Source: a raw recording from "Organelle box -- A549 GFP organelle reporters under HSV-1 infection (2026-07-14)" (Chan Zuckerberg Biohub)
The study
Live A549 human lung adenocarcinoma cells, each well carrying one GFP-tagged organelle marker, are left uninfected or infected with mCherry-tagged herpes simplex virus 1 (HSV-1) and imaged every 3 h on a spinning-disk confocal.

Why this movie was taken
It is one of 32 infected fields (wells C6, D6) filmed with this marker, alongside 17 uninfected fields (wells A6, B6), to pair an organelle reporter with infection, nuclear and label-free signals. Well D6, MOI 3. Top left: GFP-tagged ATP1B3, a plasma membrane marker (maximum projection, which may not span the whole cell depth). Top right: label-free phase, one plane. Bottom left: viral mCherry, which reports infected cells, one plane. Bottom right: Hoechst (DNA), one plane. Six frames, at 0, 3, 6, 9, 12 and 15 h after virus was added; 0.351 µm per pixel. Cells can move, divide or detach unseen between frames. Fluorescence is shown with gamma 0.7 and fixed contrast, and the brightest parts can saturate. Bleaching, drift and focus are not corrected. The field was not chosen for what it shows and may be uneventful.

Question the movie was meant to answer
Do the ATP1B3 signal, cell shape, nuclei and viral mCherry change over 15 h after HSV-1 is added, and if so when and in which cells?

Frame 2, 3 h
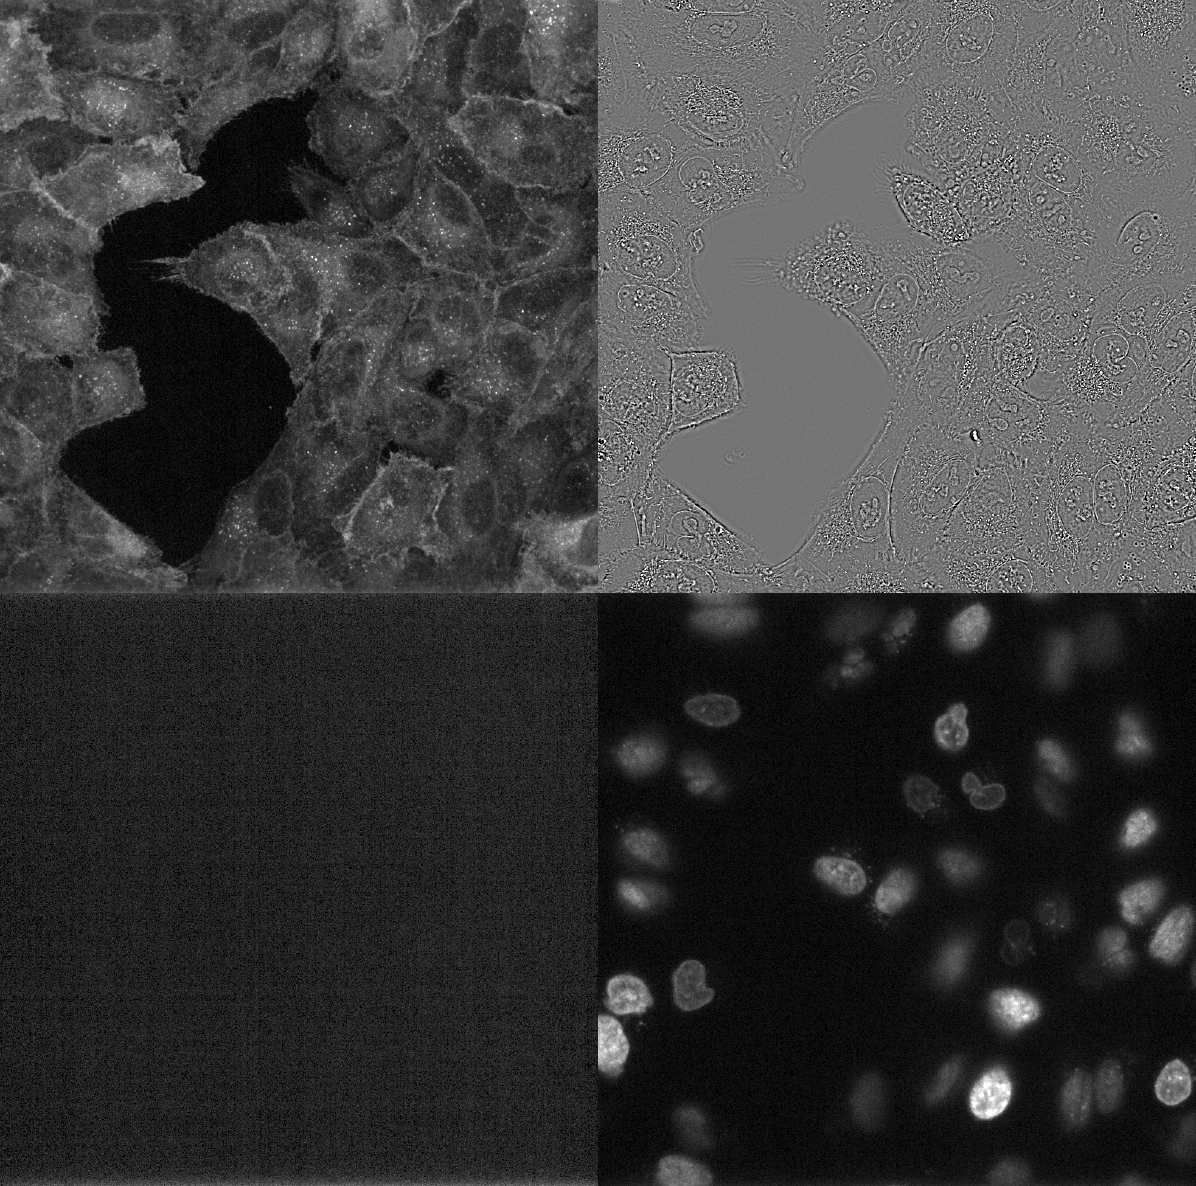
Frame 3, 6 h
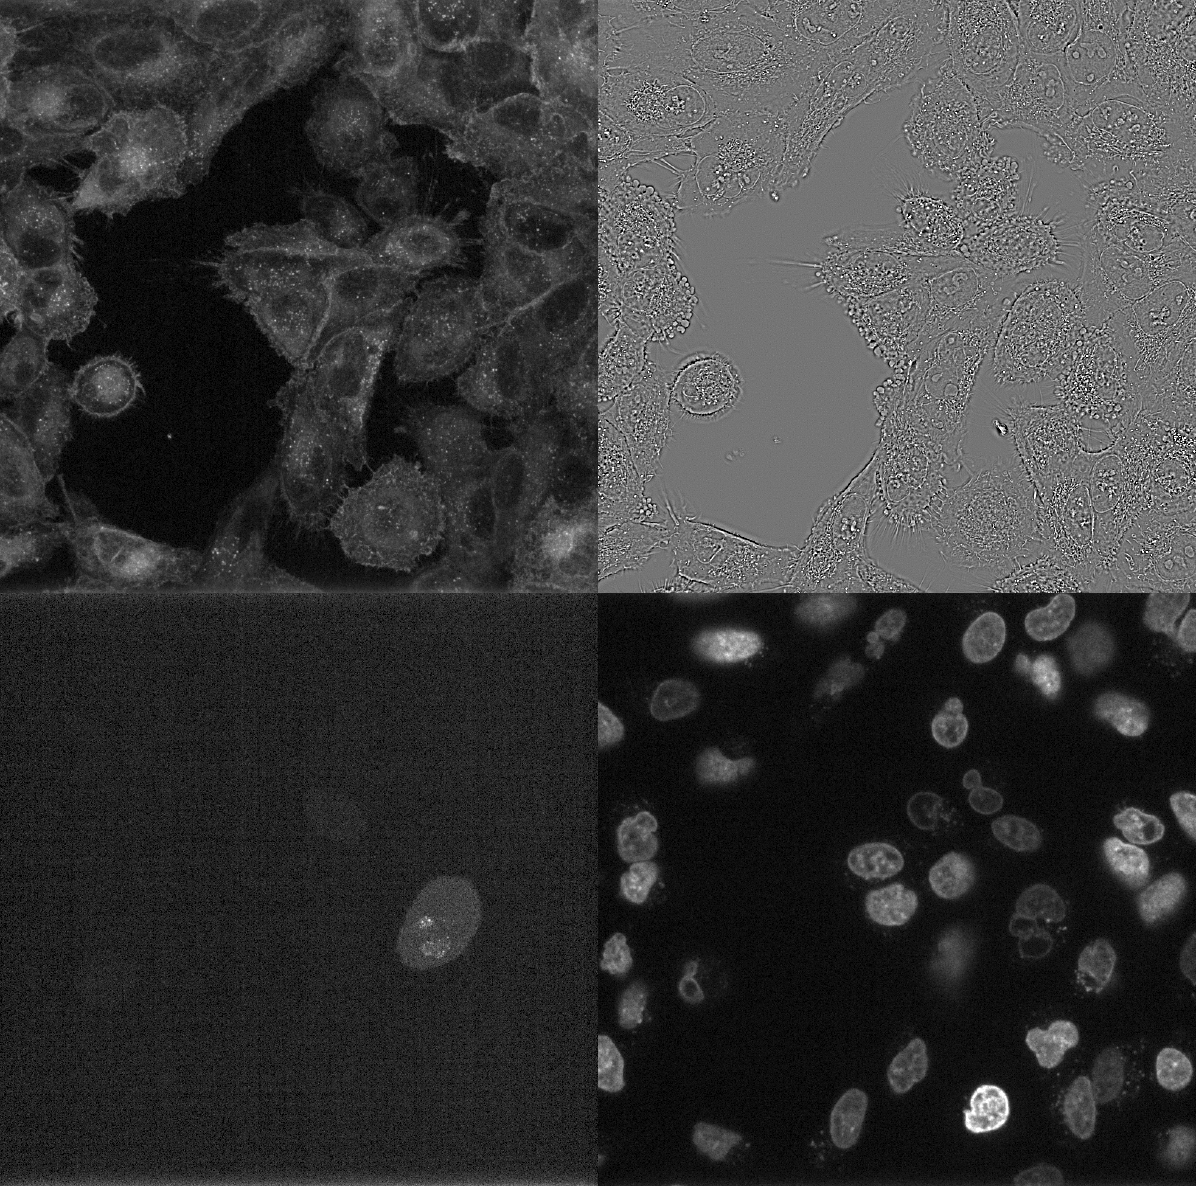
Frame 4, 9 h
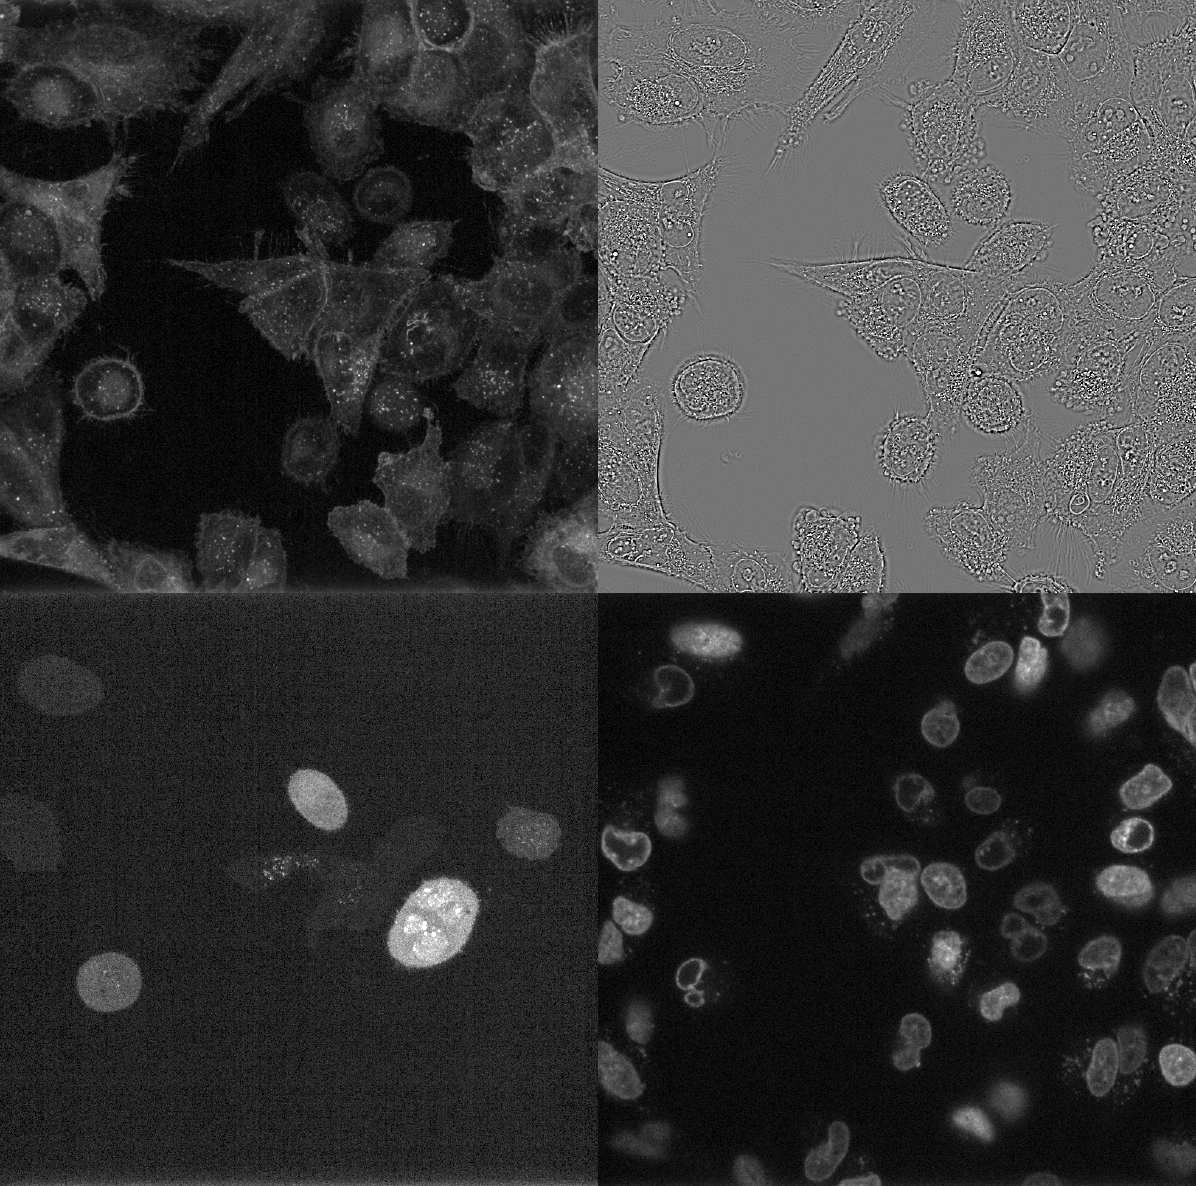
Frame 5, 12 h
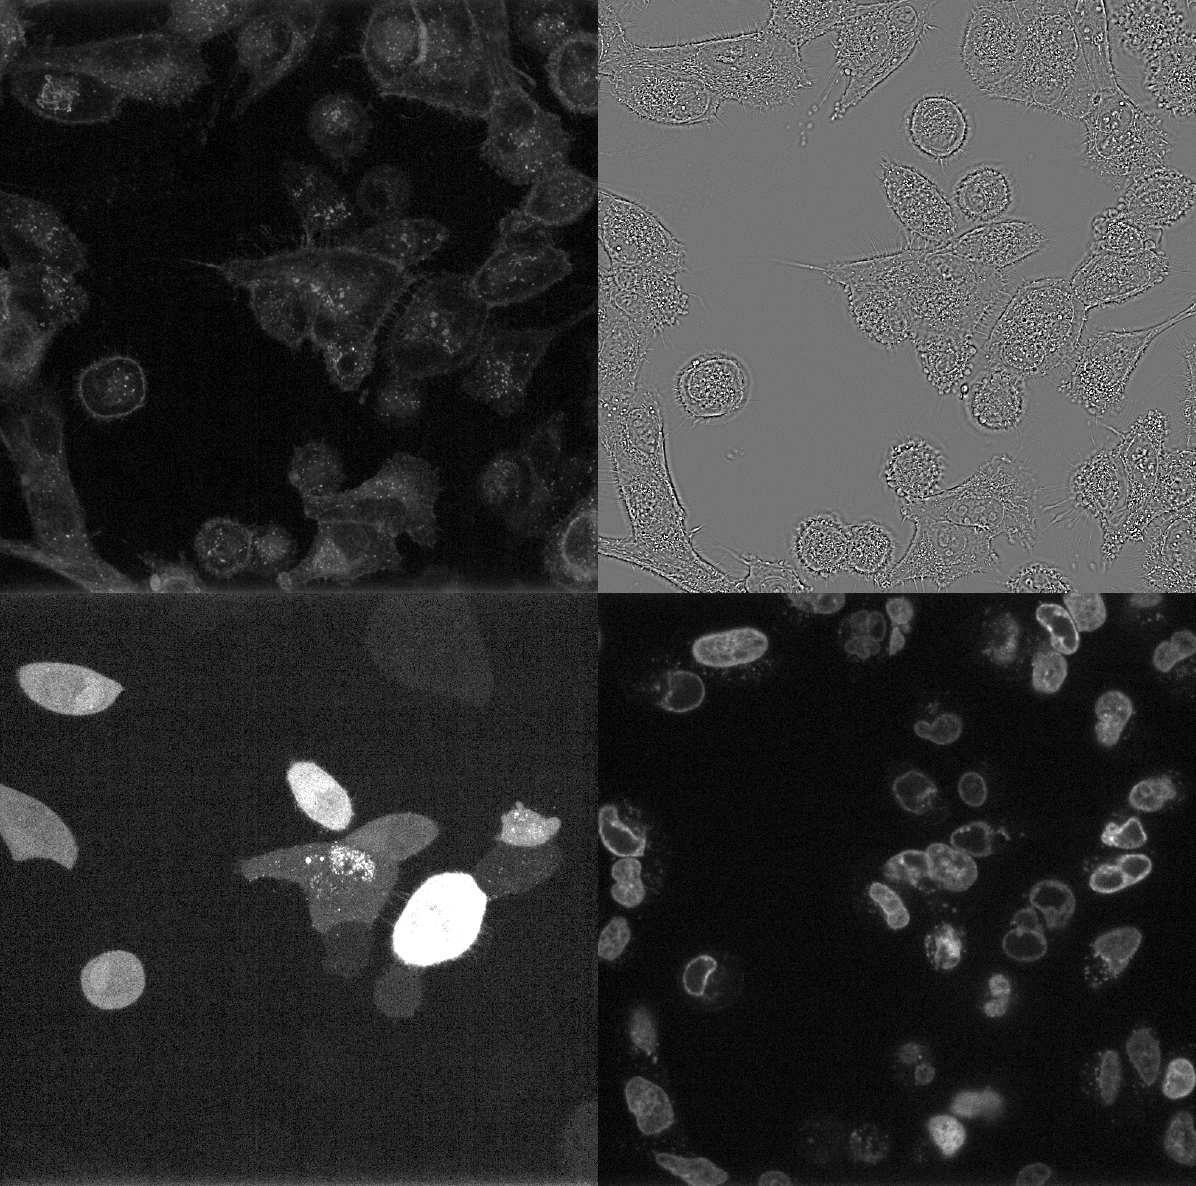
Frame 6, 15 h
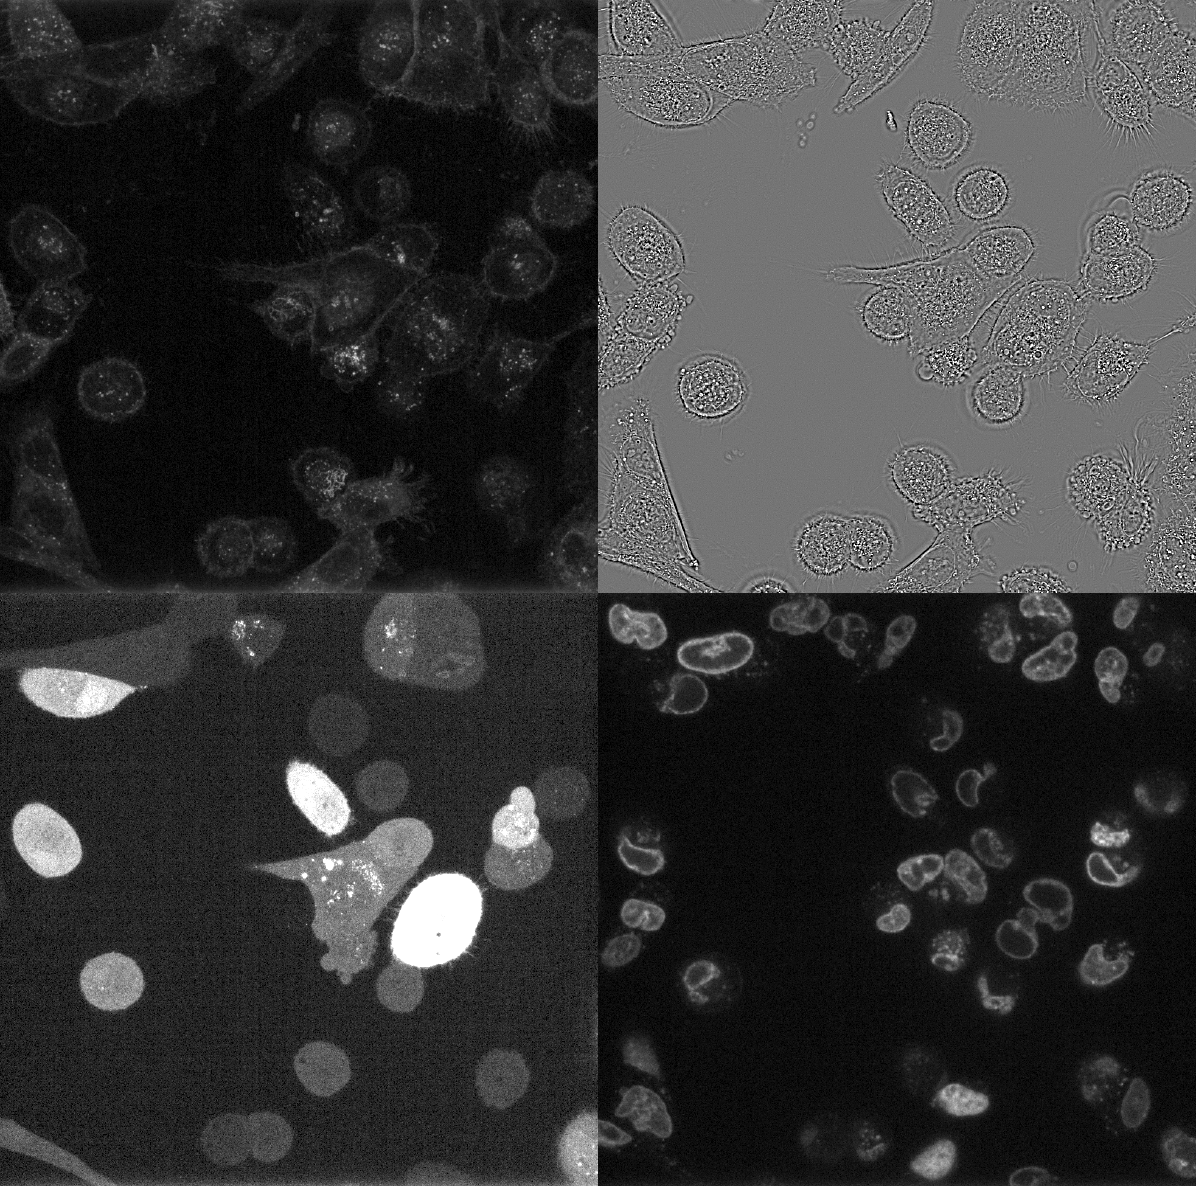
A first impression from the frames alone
Viral mCherry has two patterns from onset: bright clusters in some cells, smooth diffuse signal in others. Seen: in the tapered cell, bright clusters are already present at 9 h while its diffuse signal is barely above background. The first cell has clusters over its nuclear lobes at 6 and 9 h, before it saturates. The round gap cell and the central oval cell turn on in the same period with smooth signal, and they stay mostly smooth as they brighten, so total expression level alone does not set the pattern. In the tapered group, the cells with clusters are also the ones that stay spread. Known: HSV-1 proteins can concentrate in replication compartments or cytoplasmic assembly sites. Inference: the two patterns could be different infection programmes (productive against stalled or replication-poor), different reporter states, or the effect of cell rounding on how clusters appear in one plane.

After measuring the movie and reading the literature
Viral red label clumps in some infected cells
In about a third of the herpes-infected cell areas scored at 9 hours the virus's red label shows bright specks, often inside the nucleus, while the rest look even in the single plane imaged; whether these are stages of one known behaviour or two kinds of infection cannot be told from this movie.

What fails comes first. Clustered cells are not the spread ones: in 33 approximate regions at 9 h, 10 clustered and 23 unclustered did not differ in area, roundness or brightness. The round gap cell, called smooth, has weak spots at 9 h. 'From onset' cannot be tested with frames 3 h apart. I also looked for smooth cells becoming clustered and cannot claim it: of three candidates one was already speckled, and in the other two proportionally dimmer clusters would have been nearly invisible at 12 h.

What stands is that bright clusters of viral red signal exist in a minority of infected cells: 10 of 33 regions at 9 h, with two more weakly speckled. None passes the same test in 14 frames of two uninfected fields. All three other infected fields, from both wells, show the mixture.

The clusters often lie in nuclei. Their position exceeds a rotate-and-shift null in 6 of 11 chosen cell-frames, but not in 5, including the first cell at 6 h; one late cell has many outside the nucleus. Spots do not coincide with GFP puncta on average.

Imaging can produce the smooth look, not the clusters. The mCherry is a single slice, not a projection, so foci above or below are missed; size reduction, gamma and saturation hide faint ones. Implanted tapered-cell clusters were recovered in 9 of 9 smooth cells of grey 100 or less, but gave at most one spot in 4 of 4 brighter cells, including the oval cell. Dim smooth cells therefore lack clusters as strong as the tapered cell's in that plane; weaker ones are not excluded.

Two infection programmes are neither supported nor ruled out. Clustered and diffuse cells brighten alike and show similar nuclear hollowing (10 versus 20 cells), a weak test. Cause and mechanism are untested: they need the tag's identity, z-stacks, a replication marker and finer timing.

The likeliest account is ordinary: an mCherry-bearing viral product that fills cells and forms foci depending on cell and stage, seen through detection limits. Nearest print is tagged capsid protein VP26 aggregating in the nuclei of a growing fraction of cells (PMC3432071). mCherry-VP26 reporters exist, but the record names no tag and whole-cell filling fits imperfectly; ICP4-like foci are a rival. No source paper exists. What is new is only another live example and the wide range of cluster-to-diffuse ratios, 19 in the tapered cell against 3-7 in five others.

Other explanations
1) Two infection programmes, productive versus stalled: about 12%. For: in 9 of 9 dimmer smooth cells tested, tapered-type clusters would have been seen, so equal dimness does not fix the pattern; switching is not shown. Against: no difference between 10 clustered and 20 diffuse cells in 9-12 h brightening (0.211 vs 0.239, p=0.95) or hollow Hoechst (1.06 vs 1.03, p=0.32); the smooth oval cell has a clear Hoechst ring. Small n and a crude hollow index; a replication marker and inhibitor test cannot be run here.
2) Masking by diffuse signal and saturation: contributes for bright cells (about 70%), not the sole cause. For: 4 of 4 brighter cells lose implants. Against: 9 of 9 dimmer cells recover them.
3) Focal plane or rounding: contributes, about 25%. For: mCherry is one slice. Against: sharp Hoechst outlines in smooth cells, though the slices may differ in depth; round cells also cluster. Needs z-stacks.
4) Lysosomes or Golgi assembly sites: about 10% for early clusters, likelier for late ones. For: one 15 h cell has clusters over the GFP-rich granular area outside the nucleus. Against: no GFP-punctum excess at spots (z -0.5 to +0.3); 6 of 11 nuclear.
5) Replication compartments marked by an ICP4-type fusion: about 20%. For: nuclear foci. Against: published ones fuse into large globular areas; strong cell filling.
6) Noise, bleed-through, autofluorescence: under 2%.

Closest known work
Nearest: PMC3432071 (opened), fluorescently tagged HSV-1 VP26. Same: bright foci in nuclei of only some infected cells; cells classed none/single/grainy/aggregate; aggregates rise from 25% of nuclei at 6 h to 70% at 10 h with one GFP construct; dependence on tag, cell type and stage; aggregates exclude ICP8. Differs: known tags, fixed Vero/HeLa/RPE, mRFP tag had few aggregates, whole-cell filling not described in the passages read. Left as new: only an A549 live example with an unnamed tag, and very different cluster-to-diffuse ratios between early cells (19x against 3-7x).
PMC10901367 (opened at passages): mCherry-VP26 HSV-1 reporter for single-cell expression timing; no subcellular pattern in those passages.
PMC5378911 (opened at passages): EYFP-ICP4 foci that become enlarged replication compartments; different tag.
PMC5676043 (opened at passages): single-cell HSV-1 variability and host-protein nuclear foci; free fluorescent viral reporter.
PMC3116869 and PMC2913958 (not opened; abstracts only): VP26-mRFP accumulates in nuclei (PRV); a mutant-capsid HSV-1 aggregates in nuclei.

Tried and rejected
My earlier reading that cells switch from smooth to clustered is withdrawn: a scaled implant showed the 12 h frames could not have revealed proportionally dimmer clusters, and one candidate was already speckled. My earlier 'mainly nuclear' claim is narrowed after the rotate-and-shift null; those cell-frames were picked by eye because they had clusters. Field-wide spot counts did not always favour nuclei: 8 of 41 to 11 of 46 nuclear in other3 late, against about 38-40% nuclear area, partly cell edges and uneven bright cells. Automatic cell segmentation over-split cells, so hand-placed centres were used. First implant script stopped at a field edge and was rerun. The hollow index took the nearest nucleus; two picks lay over 20 px away, so it is a weak test.

